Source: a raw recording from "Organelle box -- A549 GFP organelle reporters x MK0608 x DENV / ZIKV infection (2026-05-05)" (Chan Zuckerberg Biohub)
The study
Live A549 human lung adenocarcinoma cells carrying one GFP organelle marker and one mCherry virus reporter are imaged with or without dengue (DENV) or Zika virus, in MK-0608, an inhibitor of viral genome replication, or its solvent DMSO.

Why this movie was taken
It is one of 16 fields of uninfected cells in 30 µM MK-0608; a matching DMSO well (B2) was also filmed. No virus was added here. Top left: GFP-SEC61B (endoplasmic reticulum), maximum projection that may not span the whole cell depth. Top right: label-free phase, one plane. Bottom left: mCherry pAL40, a DENV infection sensor; from general knowledge, such sensors are anchored in the endoplasmic reticulum and enter the nucleus once cut by the viral protease. Bottom right: merge, GFP green, mCherry magenta. Spinning-disk confocal, 0.353 µm per pixel. Four frames, at 0, 6, 12 and 18 h after the first; time since drug addition is not stated. Cells can move, divide or detach unseen between frames. Fluorescence is reduced in size, with gamma 0.7 and fixed contrast; the brightest parts can saturate. Bleaching, drift and focus are uncorrected.

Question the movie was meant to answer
In uninfected cells given MK-0608, what do the endoplasmic reticulum, the sensor's location and the cells' shape and number look like over 18 h, and does anything change?

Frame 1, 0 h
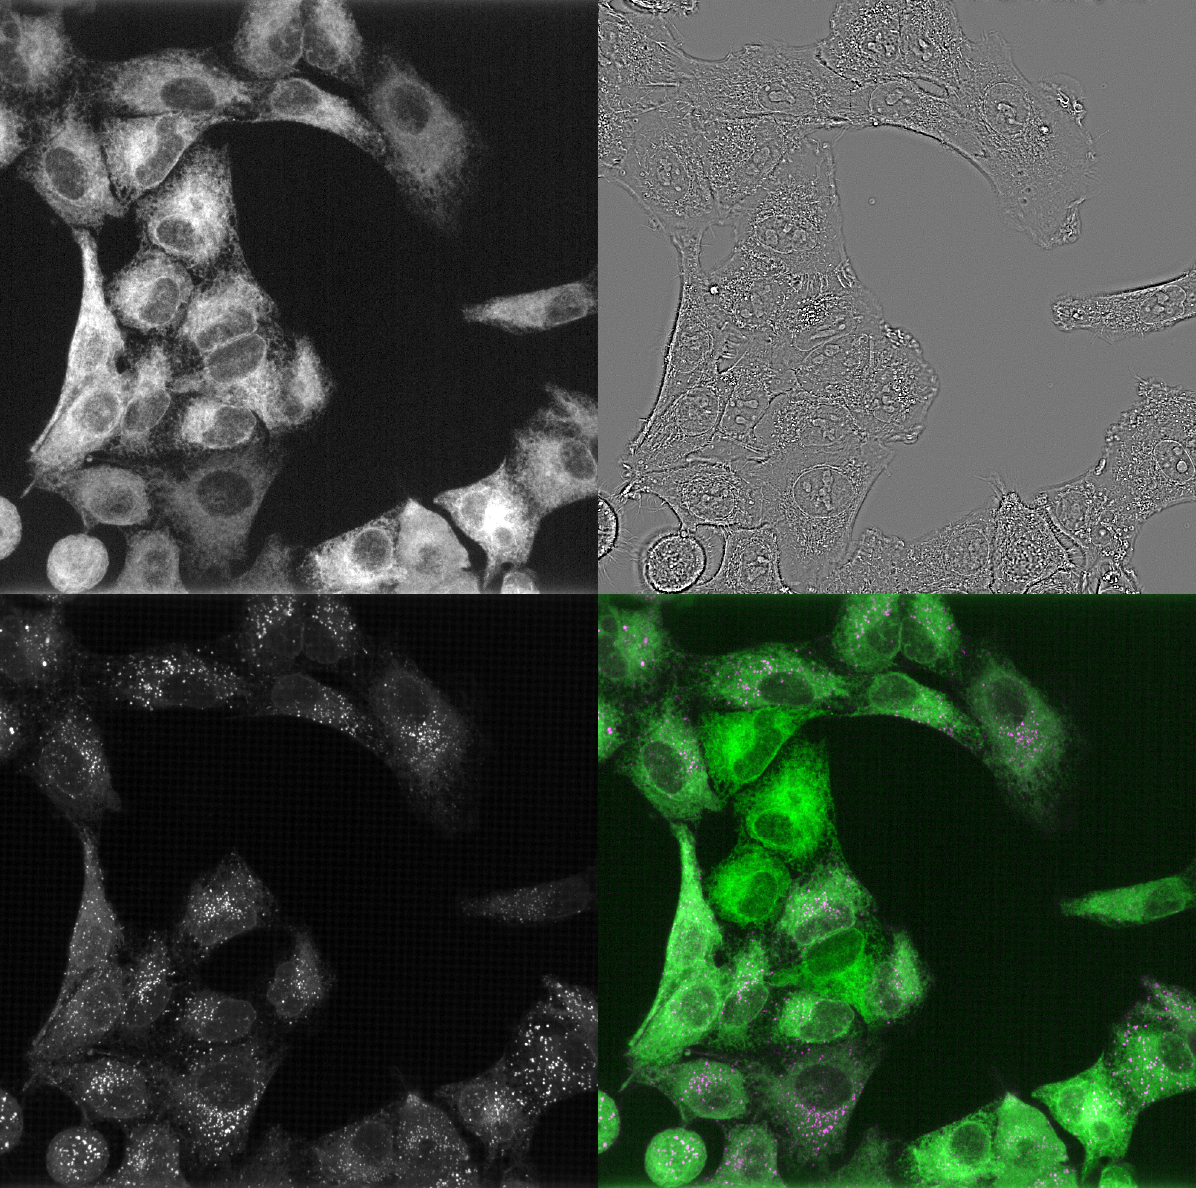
These A549 epithelial cells carry GFP-SEC61B, a subunit of the ER translocon, so the signal maps the membrane where secretory and membrane proteins are made, and where flaviviruses would build replication sites. The ER is continuous with the nuclear envelope: it rims the dark nuclei, is dense beside them and thins into a lacy network toward the cell margins. Most nuclei are oval, but a few are already lobed, notably in the uppermost cell of the central cluster and in an ER-bright cell at lower right. The sensor should stay on ER membranes until a viral protease frees its mCherry to enter the nucleus. MK-0608, a nucleoside analogue, blocks viral RNA synthesis once converted to its triphosphate (PMC4862633); with no virus here, the movie probes the drug's effect on the host and the sensor's resting behaviour.

The sensor looks uncleaved: its signal is faint and cytoplasmic with bright puncta and thin nuclear rims, and no nucleus clearly stands out above its cytoplasm. The puncta are probably lysosomes holding degradation-resistant mCherry, though aggregates are possible. Several cells in the central cluster have strong SEC61B but almost no sensor, so they could not report infection.

Most cells are flat and attached, with clear nucleoli, in a subconfluent sheet bordering open space. Two rounded cells near the lower left edge could be mitotic or detaching; one frame cannot decide. Prior drug exposure is unknown, so this is not necessarily an untreated baseline.

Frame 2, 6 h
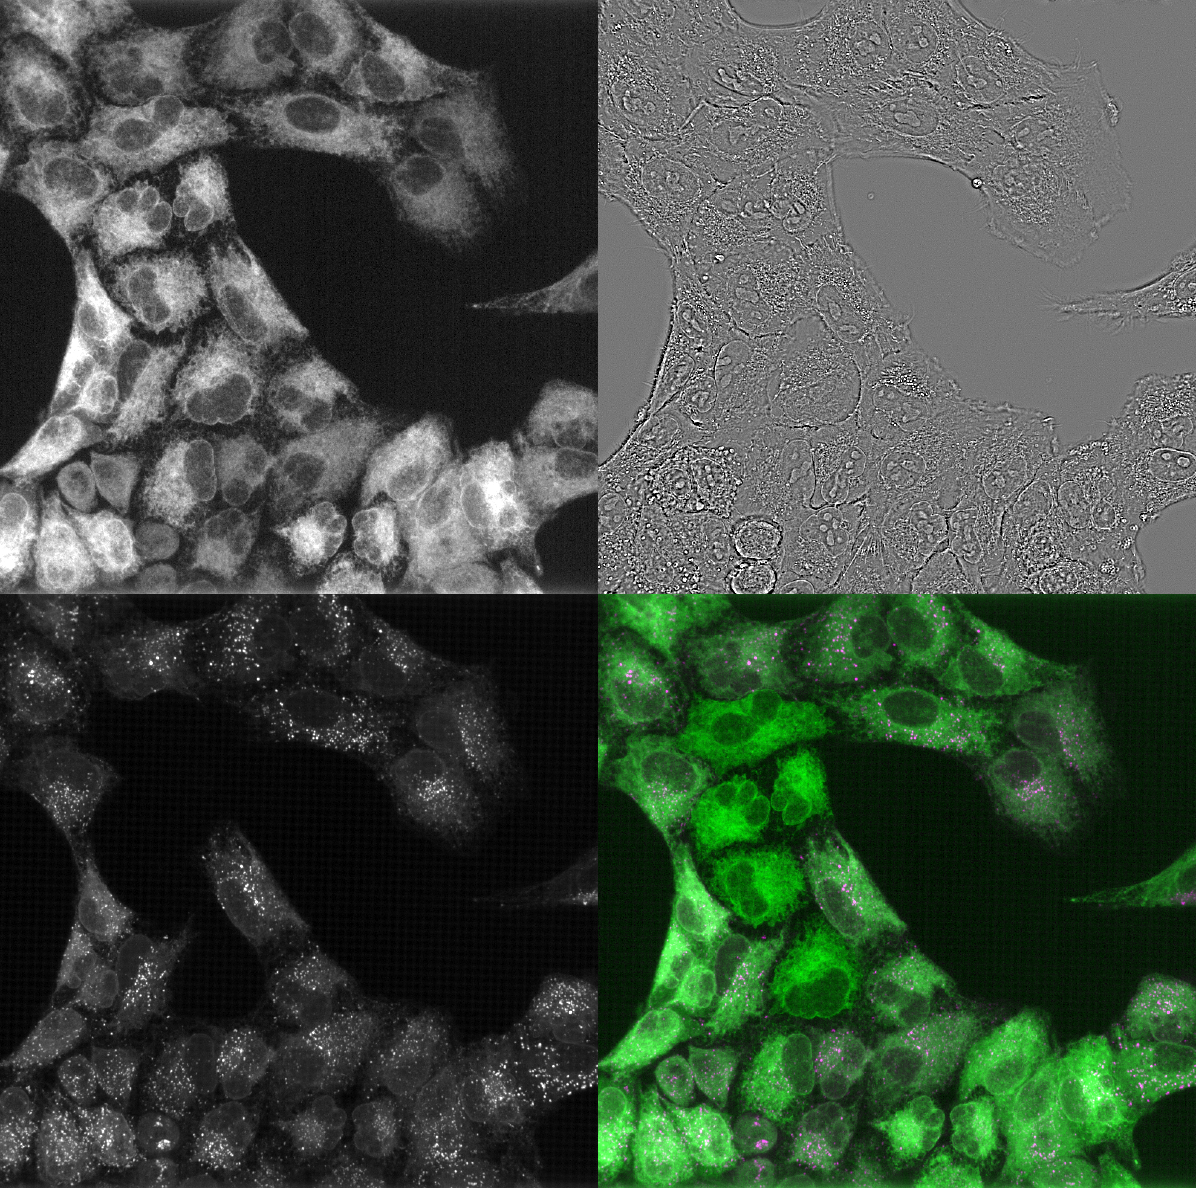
The population is growing and spreading rather than dying back: cells now cover about two-thirds of the field, up from half, and the central cluster has joined the lower-right group across what was open space. Division, migration and cells entering from outside could all contribute. The sensor-poor lineage offers a natural tag: four such cells have become five, two of them now smaller neighbours with matching lobed nuclei, so one probably divided. A dim SEC61B cell at the upper-right margin also appears to have become two. No furrowing cell was caught.

Lobed or indented nuclei, outlined by SEC61B in the nuclear envelope, are more common than at 0 h, when a few cells already had them. In early G1, nuclei can reassemble lobed around the centrosome, which fits the new pairs. That cannot explain the uppermost sensor-poor cell, whose nucleus was lobed at the start and is still bilobed. Similar nuclei occur in DMSO wells, so the drug is not needed to produce them; crowding or faulty mitosis remain possible.

The ER stays reticular, and the sensor remains cytoplasmic and punctate, with no nuclear entry. The earlier rounded cells are no longer identifiable. At the lower edge two rounded cells of similar size now touch, perhaps newly divided sisters, although two rounded neighbours would look alike.

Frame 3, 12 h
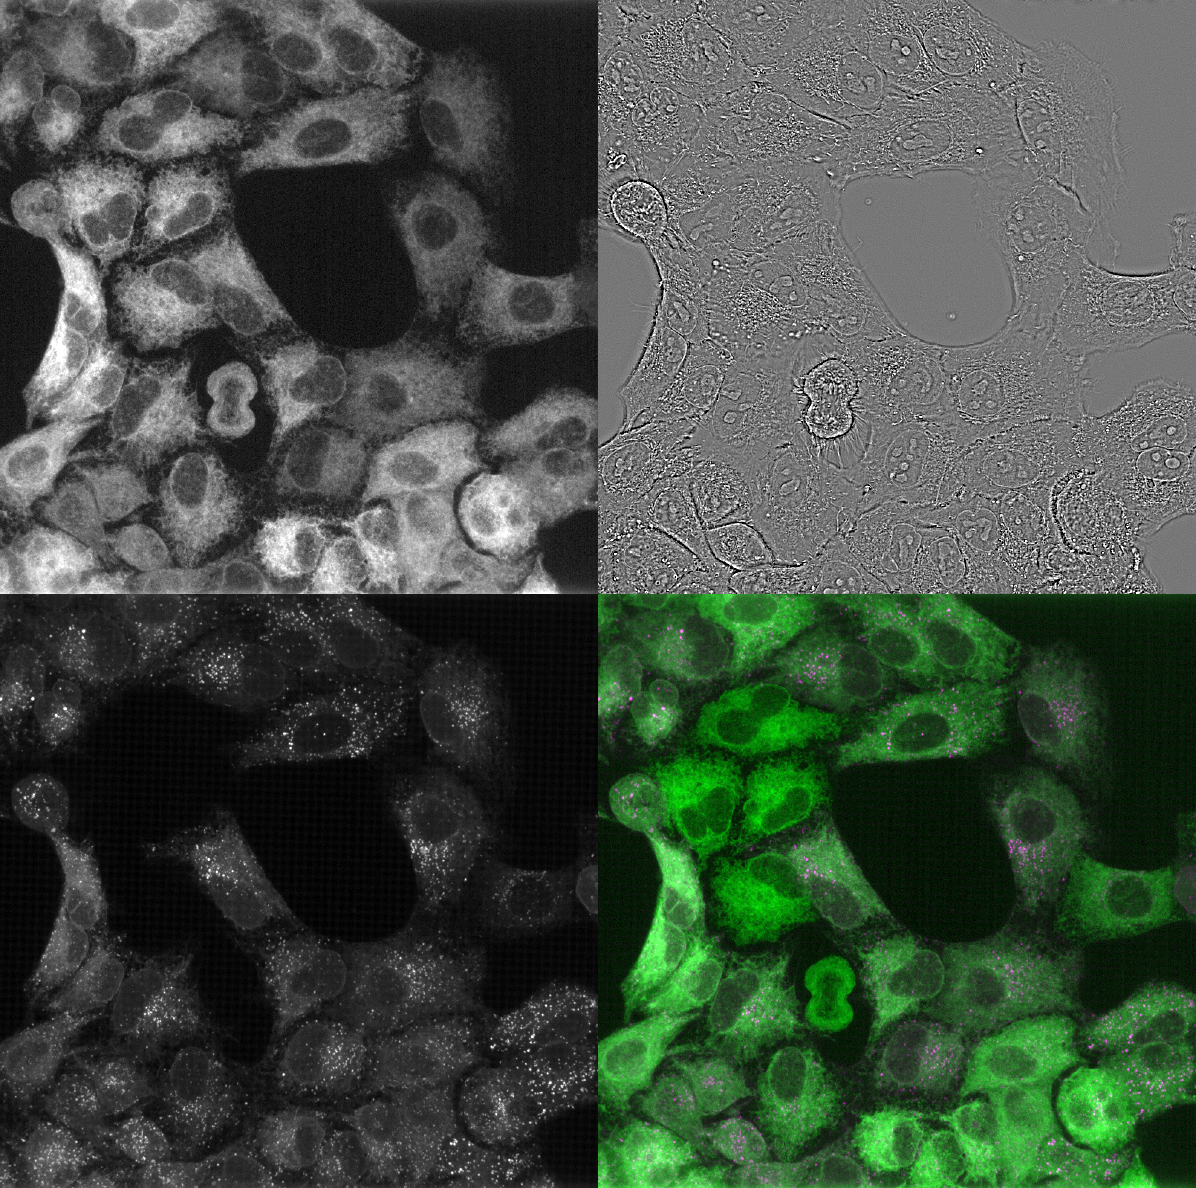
The cells are still cycling in MK-0608: one sensor-poor cell in the central cluster is now caught in late anaphase or early cytokinesis. It has rounded, is pinched at its equator and is held by retraction fibres. SEC61B shows its ER pushed into a peripheral shell around a cleared spindle and chromosome zone, as in other mitotic mammalian cells (PMC9066052). Its position suggests it is the large lobed-nucleus cell from 6 h, so lobing need not mark early G1 or block mitosis. The two paired lineage cells have spread and their nuclei are less lobed, which supports post-mitotic remodelling there.

The sheet is also closing its gap. Upper-right cells have moved down to meet the lower group, and the spindly cell beside them has probably flattened and joined, enclosing a largely smooth-edged hole.

Interphase ER stays reticular, and the sensor remains cytoplasmic and punctate, outside nuclei. A sensor-bearing rounded cell on the left margin could be mitotic or detaching. The ER-bright cell at lower right, whose nucleus has been in several lobes since 0 h, has also rounded; SEC61B still rims each lobe, so its envelope has not broken down, and it may be approaching mitosis or only contracting.

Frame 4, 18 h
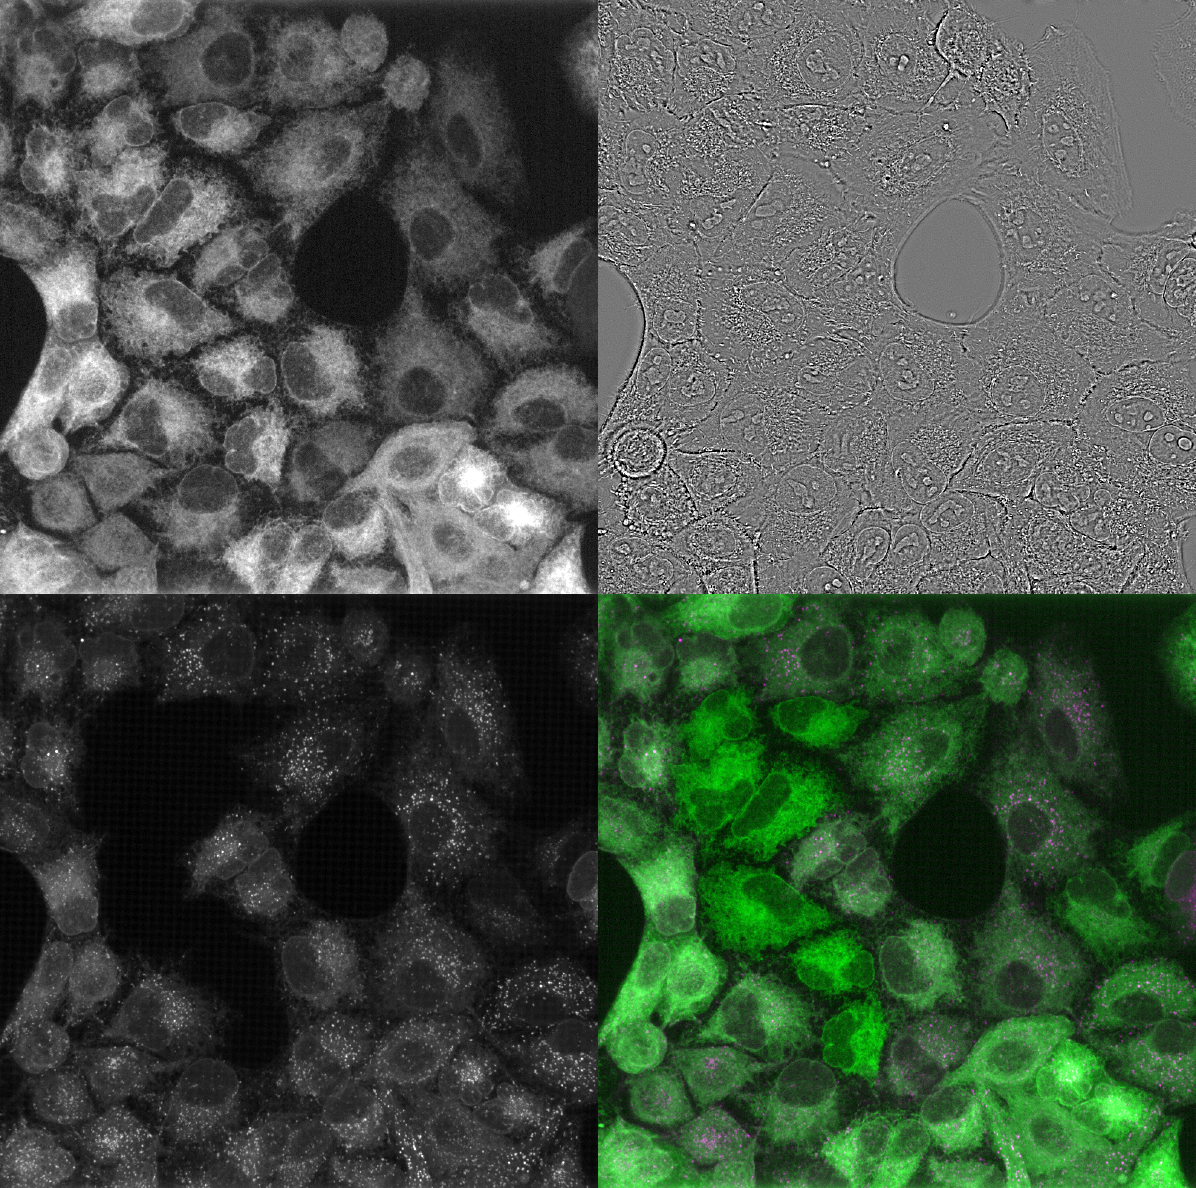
The dividing sensor-poor cell has completed cytokinesis: two smaller, flattened daughters with strong SEC61B now occupy its place, both with lobed nuclei. This is the clearest evidence here that lobing can follow a completed division. The lineage has grown from five to seven cells; the uppermost member, lobed since 0 h, has been replaced by two, so it probably divided too. The sensor-bearing cell beside the hole has likewise given way to a matched, lobed pair. The rounded SEC61B-bright cell at lower right has been replaced by two whose nuclear lobes surround dense ER, probably at the centrosome. Two adjacent rounded cells at the upper edge may be a further division, but could be detaching.

The hole has shrunk to about 40% of its area, from roughly 2,600 to 1,050 µm², with a smooth, rounded edge. This suggests a contractile actin cable, although crawling and crowding could contribute.

Interphase ER remains reticular. The sensor stays punctate and cytoplasmic, with faint nuclear rims that fit ER anchoring. Its brightest puncta have faded by about a third since 0 h, as in DMSO wells, so bleaching, turnover or dilution by division is likelier than a drug effect. Over 18 h, MK-0608 neither stops proliferation nor visibly triggers the sensor. Cell cover rose from 51 to 81%, within the range of three DMSO fields, but modestly slower cycling could still be hidden.

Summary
The ER of these A549 cells, mapped by GFP-SEC61B, is continuous with the nuclear envelope and extends as a network toward the cell edge. An uncleaved sensor should stay on this membrane. At 0 h the cells formed a subconfluent sheet, with reticular ER, a few lobed nuclei and the sensor faint and punctate in the cytoplasm. By 6 h more cells filled the field, and lobed nuclei were more common. At 12 h a sensor-poor cell was dividing, with its ER excluded from the spindle and chromosome zone, while neighbouring cells enclosed a gap. By 18 h that cell had been replaced by two flat daughters, and the gap had shrunk to about 40% of its area. The sensor-poor group went from four cells to five by 6 h and seven by 18 h, most simply by division. The sensor showed no nuclear accumulation at any time, as expected without viral protease and as in mock-infected cells carrying a similar reporter (PMC9640912), and interphase ER kept its organization while the cells grew and divided.

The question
Largely answered for this field. All four frames show reticular interphase ER and a cytoplasmic, punctate sensor without nuclear accumulation. Cells remain mostly flat and attached. Their number rises from roughly 30 to about 50, although migration and field edges blur the count. Cell cover rises from 51 to 81%, against 48–49 to 72–86% in three DMSO fields, so no growth arrest is apparent. The 12 and 18 h frames show that division still completes in 30 µM MK-0608. The visible changes are crowding, smaller cells, gap closure and more lobed nuclei; lobed nuclei also occur in DMSO. The brightest sensor puncta fade by about a third, in both wells, so this is not a drug-specific change. A few rounded cells have unresolved fates, so low-level death cannot be excluded. Six-hour intervals, unknown prior exposure and one well per condition mean that modestly slower cycling, or a small drug effect on how often nuclei are lobed, cannot be judged.

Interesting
1. Lobed nuclei. The 12 h mitosis produced lobed daughters, which fits reassembly after division. However, the uppermost sensor-poor cell had a lobed nucleus at 0, 6 and 12 h before two cells replaced it, so early G1 alone does not explain lobing and lobing probably does not prevent division. Similar nuclei in DMSO argue that the drug is not required. In other cells, lobulation follows faulty envelope reassembly when microtubules detach from the centrosome at telophase (PMC4350100). The cause here is uncertain. Score lobing blind in both wells and film chromatin and centrosome markers every few minutes.

2. Heritable sensor loss. Sensor-poor cells stay sensor-poor through division while SEC61B remains strong, probably through silencing or loss of the transgene. A sensor-poor cell in a DMSO field also appears to give sensor-poor daughters, so the drug is not the cause of every case. The lineage pattern is fairly convincing; the mechanism is a guess. Such cells would be false negatives in infected wells. Sort them, test for the transgene by PCR, and try a histone deacetylase inhibitor.

3. Smooth-edged gap. Its rounded, shrinking outline suggests a contractile actin cable, which in other epithelia makes gap edges smooth and round while crawling leaves them rough (PMC4510701). Confidence is low because crawling and crowding also fit. Image F-actin and myosin II, cut the edge with a laser, or inhibit myosin.

